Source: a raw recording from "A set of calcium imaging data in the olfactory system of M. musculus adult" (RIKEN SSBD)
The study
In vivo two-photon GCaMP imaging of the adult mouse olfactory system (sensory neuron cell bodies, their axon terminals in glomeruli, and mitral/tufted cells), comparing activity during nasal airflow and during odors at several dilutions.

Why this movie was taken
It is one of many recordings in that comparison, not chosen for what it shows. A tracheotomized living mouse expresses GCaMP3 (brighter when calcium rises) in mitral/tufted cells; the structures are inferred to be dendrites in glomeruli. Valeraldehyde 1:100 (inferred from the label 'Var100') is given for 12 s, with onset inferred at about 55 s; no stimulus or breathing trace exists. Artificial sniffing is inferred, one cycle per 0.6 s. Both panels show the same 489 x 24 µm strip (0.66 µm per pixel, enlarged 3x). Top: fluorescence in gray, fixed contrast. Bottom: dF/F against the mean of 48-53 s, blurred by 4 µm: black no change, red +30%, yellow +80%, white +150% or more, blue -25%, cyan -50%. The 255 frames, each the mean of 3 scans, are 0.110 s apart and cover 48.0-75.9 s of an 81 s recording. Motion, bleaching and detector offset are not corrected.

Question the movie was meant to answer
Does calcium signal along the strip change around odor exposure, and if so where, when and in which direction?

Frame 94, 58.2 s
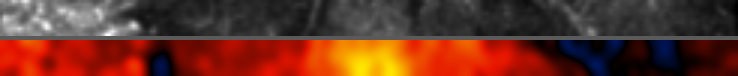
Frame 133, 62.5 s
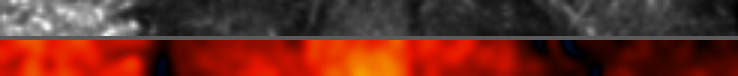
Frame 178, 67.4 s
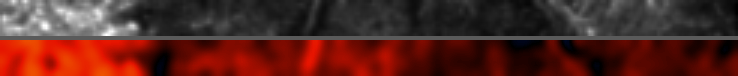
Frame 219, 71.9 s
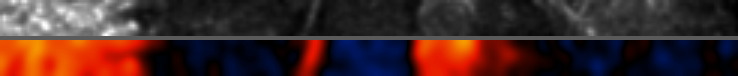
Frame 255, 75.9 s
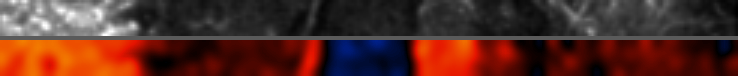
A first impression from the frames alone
After odor, the strongest responder loses both its calcium level and most of its sniff rhythm, while neighbours are driven harder than before odor. Seen: from about 68.5 s the central glomerulus lies 8–10% below its pre-odor mean with only a weak sniff ripple. The low area fills nearly the same sharply bounded territory that odor had excited. Over the same sniffs, the dense tufts crest near 55% and the rounded domain near 50%. Initial response size alone does not predict the outcome, because the rounded domain began almost as strongly yet rebounds; it had, however, declined further by late odor. Known: airflow and odor can excite the same receptor neurons, so adaptation could remove airflow drive as well. Inference: the central glomerulus may have lost its airflow input through receptor adaptation or presynaptic inhibition, while other glomeruli gain drive or are released from lateral inhibition. The earlier summary reports the same mixture in four trials, which makes chance unlikely but leaves repeatable movement possible.

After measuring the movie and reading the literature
After an odor, one glomerulus dims, neighbours rebound
When a 12-second odor ends, the most strongly excited glomerulus in this strip of a mouse's olfactory bulb stays dimmer than before the odor and pulses less with each sniff, while two nearby areas dip and then pulse about two to three times harder, in all four repeat trials.

The tests that would settle the cause could not be run: there is no valve-only trial, axon or glutamate imaging, dose series or reference channel. What follows is four repeats of one field.

When the odor ends, glomeruli in this strip do not simply return to how they were. The central one, which had nearly doubled its fluorescence, drops to 8-12% below its pre-odor level in 4 of 4 trials and stays there to the end of the excerpt. All 44 post-odor sniffs examined lie below the pre-odor range of their own trial. On the same sniffs the dense tufts and the rounded domain across the dark gap brighten by about 30-40%, with sniff swings 1.6-1.8 and 2.6-3.7 times larger, again in 4 of 4.

Two parts of the first reading need trimming. The central ripple falls by about 40% against the pre-odor state, with overlapping single-sniff ranges. It ends at the size seen in the dark borders, so the glomerulus's own loss may be larger, but this cannot be isolated. And not all neighbours are driven harder: the left and right regions end near baseline, which also argues against a general change of flow, brightness or focus.

Sniff timing helps. During odor every region peaks earlier, by about 65-90 ms; after odor it goes back to air timing or later. The rounded domain also dips to baseline before climbing, in 4 of 4 trials. Both favor an enhanced response to sniffing over persisting odor. Against that, timing keeps settling for several seconds, and the right area's ripple is about a fifth larger, so lingering weak odor or a flow change may contribute.

The mechanism is untested. Reduced sensory drive is plausible: prolonged odor lowers later responses through peripheral input (PMC4585128), and suppressed mitral/tufted calcium usually accompanies reduced glutamate (PMC8059884). Hyperpolarization after strong firing would look the same. Inhibition from the rebounding areas is also open: the central level moved opposite to the rounded domain in 3 of 4 trials.

Averaging, blur and lateral drift cannot make opposite changes on either side of one border; local depth change is unlikely but the central texture changed more than its flanks.

Habituation and off-responses are known. The paired, opposite change in sniff rhythm was not found in print, but the source paper could not be reached and its Fig. 5/S5 may plot these traces.

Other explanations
1. Residual low-dose odor sustaining the tufts and rounded domain. For: both respond to odor; the rebound declines; phase is still settling at 68.5-71 s. Against: dip to 0-1% before the rise in 4 of 4; timing no longer odor-like. A weak odor may peak later in the sniff and could drive non-monotonic glomeruli, so not excluded. 0.3 for the rebound; does not explain the undershoot by itself.
2. Changed airflow after valve switching. For: every region, even the barely responding right one, advances about 65-90 ms during odor; the right area's ripple is 18-28% higher after odor and its phase relaxes over seconds. Against: a common flow change would not give 0.6-fold, 1-fold and 3-fold ripple side by side, unless receptor types differ strongly in flow sensitivity. Alone 0.08; contribution plausible.
3. Movement or focus. For: small repeatable shift; central texture loss. Against: opposite signs across one border, stable flanking texture. 0.05.
4. Bleaching or saturation. Against: neighbours rise; pre-odor central gray level is 0.078, 0.081, 0.075, 0.075 in the four movies. Below 0.03.
5. Lateral inhibition of the central glomerulus by the rebounding areas. My first draft dismissed this too firmly. For: central crosses zero as the rounded domain starts to climb, and slow central level runs opposite to the rounded domain in 3 of 4 trials (-0.39, -0.80, -0.47; +0.54 in one) and to the tufts in 3 of 4 (-0.69, -0.71, -0.51; +0.27). Against: central reaches zero before most of the rebound; the changes are about 0.01-0.03. 0.25.
6. Mitral/tufted hyperpolarization without loss of input. Fits level and ripple; untested. 0.25.

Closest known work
Nearest opened: PMC4585128 (passages): mitral/tufted GCaMP2 glomeruli respond less to odor for minutes after a 30-s exposure, attributed to reduced peripheral input. Same: reduced drive after prolonged odor. Differs: tests odor pulses, with no air-driven sniff ripple, undershoot or neighbouring rebound in the passages read.

PMC8059884 (passages): suppressive mitral/tufted calcium signals usually come with reduced glutamate; proposes receptor adaptation, receptor inhibition or loss of ongoing drive. Differs: a window to 500 ms after odor, not a lasting state.

PMC4219419 (passages): mitral cells occasionally show off-responses; none detected in almost 1000 tufted cell-odor pairs. Differs: cell bodies, no sniff ripple.

PMC3578271 (passages): off-responses in 2% of responding glomerular regions; other cell class, no paired suppression.

PMC13116878 (passages): airflow supports glomerulus-specific basal activity; no state after odor.

PMC5951802 (passages): habituation during prolonged odor; no matching undershoot passage.

PMC4672005 (passages) and PMC11908152 (only its heading came back): nothing usable on post-odor air responses.

PMC3761593 ('odor afterimage'): not in the open collection, known only by title.

Left as new: opposite changes of air-driven sniff ripple in adjacent glomerular areas after one odor.

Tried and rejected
First ROI placement used 960-pixel display coordinates on a 738-pixel movie and was discarded. Gray-panel dF/F exaggerates the dip because the display black point is subtracted, so color values were used. The first palette was slightly wrong (median residual 9) and was refitted. Bleaching and pure lateral drift rejected. The idea that the rebound keeps odor-like sniff timing failed. My draft claim that the central level does not track the neighbours was contradicted in 3 of 4 trials and is withdrawn. The general phase advance during odor stays unexplained; part of the phase drift may be a small frequency error.

Processing: averaging 3 scans (0.11 s) lowers a 0.6 s rhythm equally everywhere, and the 4 µm blur mixes only near borders, so neither makes opposite changes inside areas tens of µm wide. Baseline choice is covered by the pre-odor sniff range. The strip is one thin plane and excerpt, so out-of-plane light is not excluded and nothing outside it was sampled.

